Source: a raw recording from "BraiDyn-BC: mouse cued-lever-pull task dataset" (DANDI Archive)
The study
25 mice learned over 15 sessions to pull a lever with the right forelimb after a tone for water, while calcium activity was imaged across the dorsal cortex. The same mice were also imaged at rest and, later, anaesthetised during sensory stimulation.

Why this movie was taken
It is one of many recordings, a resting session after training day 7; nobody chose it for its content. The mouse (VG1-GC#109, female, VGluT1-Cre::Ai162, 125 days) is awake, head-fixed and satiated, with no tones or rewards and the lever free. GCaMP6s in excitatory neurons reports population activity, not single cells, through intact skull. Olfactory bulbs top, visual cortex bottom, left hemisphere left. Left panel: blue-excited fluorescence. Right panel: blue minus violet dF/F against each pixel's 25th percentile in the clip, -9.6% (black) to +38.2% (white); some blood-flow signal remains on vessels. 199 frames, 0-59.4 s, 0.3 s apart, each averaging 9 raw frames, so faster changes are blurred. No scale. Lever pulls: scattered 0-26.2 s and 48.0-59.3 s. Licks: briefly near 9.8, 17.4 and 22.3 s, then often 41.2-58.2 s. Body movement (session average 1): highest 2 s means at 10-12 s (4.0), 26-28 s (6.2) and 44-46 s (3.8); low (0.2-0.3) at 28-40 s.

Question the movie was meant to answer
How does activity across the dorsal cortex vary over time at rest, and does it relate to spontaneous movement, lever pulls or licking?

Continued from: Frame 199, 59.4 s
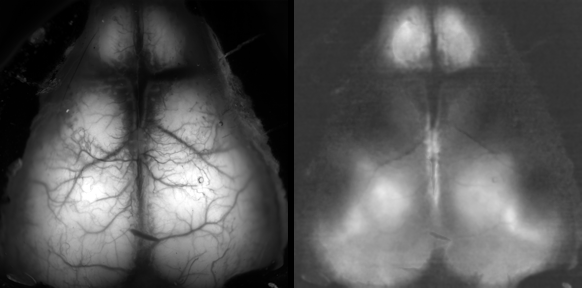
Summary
Excitatory neurons of the dorsal cortex work as mirrored bilateral networks, linked by callosal, corticocortical and thalamic pathways; their GCaMP6s signal reports summed population activity. Activity never settled. Frontal-lateral and posterior networks alternated within a second or so (0–7.5 s), sank together (2.1, 8.7, 18.9 s) or combined in a near-global burst (21.3 s). Frontal activation at 9.0 s passed to posterior cortex during a pull and strong movement (10.8 s), leaving a deep frontal-lateral low by 12.9 s. A posterior-and-bulb state followed at 24.6 s and strengthened during the strongest movement.

During near-stillness (28–40 s) frontal waves continued and a midline pattern appeared at 34.8–36.0 s, while the olfactory bulbs stayed low from about 29 s. Cortex and bulbs then rose together at 40.5 s, leading to a strong right posterolateral burst at 42.3 s. Licking and movement accompanied prolonged posterior activity, broken by a deep shutdown in a pause between lick bouts (51.6–53.1 s) and a shallow one during licking (55.5 s). The posterior-and-bulb state returned by 59.4 s. Shared thalamic or arousal drive, with local inhibition, probably produces these transitions.

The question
Partly answered. Activity varies strongly within fractions of a second, in recurring bilateral patterns. Body movement tracks posterior cortex and bulbs closely: over 2 s averages, rank correlation is about 0.9 for the bulbs, central patches and visual cortex, but about -0.1 for frontal motor cortex. Another resting recording of the same mouse, eight sessions later, shows the same posterior and bulb link (0.8–0.9), with frontal cortex higher when still. This agrees with other mice, where locomotion activates limb and visual cortex while anterolateral frontal cortex fluctuates most during rest [PMC10592480].

Frontal or lateral activation preceded licks by 0.7–1 s at 9.0, 21.3 and 40.5 s, but similar frontal waves at 29.4 and 30.6 s occurred without licks or pulls. Frontal cortex rose with the lick bout at 43.5 s but not consistently with later ones. Pulls have no consistent signature, and the early ones coincide with licks. Behaviour therefore seems to bias internally generated dynamics. One minute, few events, unmeasured whisking and residual blood signal prevent a causal answer.

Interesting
1. A lateral somatosensory patch in each hemisphere fires with frontal cortex (4.8, 7.5, 15.6 s), yet stays low between active neighbours in the posterior state (11.7, 24.6 s). It could be whisker, face or secondary somatosensory cortex, controlled by whisker movement or local inhibition. The pattern is clear; its identity and cause are uncertain. Whisker stimulation in this mouse would map it; whisker video and recordings from inhibitory neurons would test the cause.

2. Before about 40 s the bulbs largely rise and fall with posterior cortex and stay low during stillness; afterwards they often oppose cortex from moment to moment (50.7, 54.9, 57.0 s). Sniffing or arousal could change their coupling. I am moderately sure of the changing relation and unsure of the cause. Respiration and pupil recordings, with odour control, would separate these explanations.

3. Shutdowns differ in order. At 18.0–18.4 and 51.5–52.0 s frontal cortex falls first and visual cortex about 0.4 s later; at 28.1 and 55.2 s areas fall together within about one frame. Spreading inhibition could explain the first kind and loss of shared drive the second. I am moderately sure of the order, less of the mechanism. Faster imaging with better blood-flow correction, thalamic recordings and brief optogenetic frontal silencing could test it.

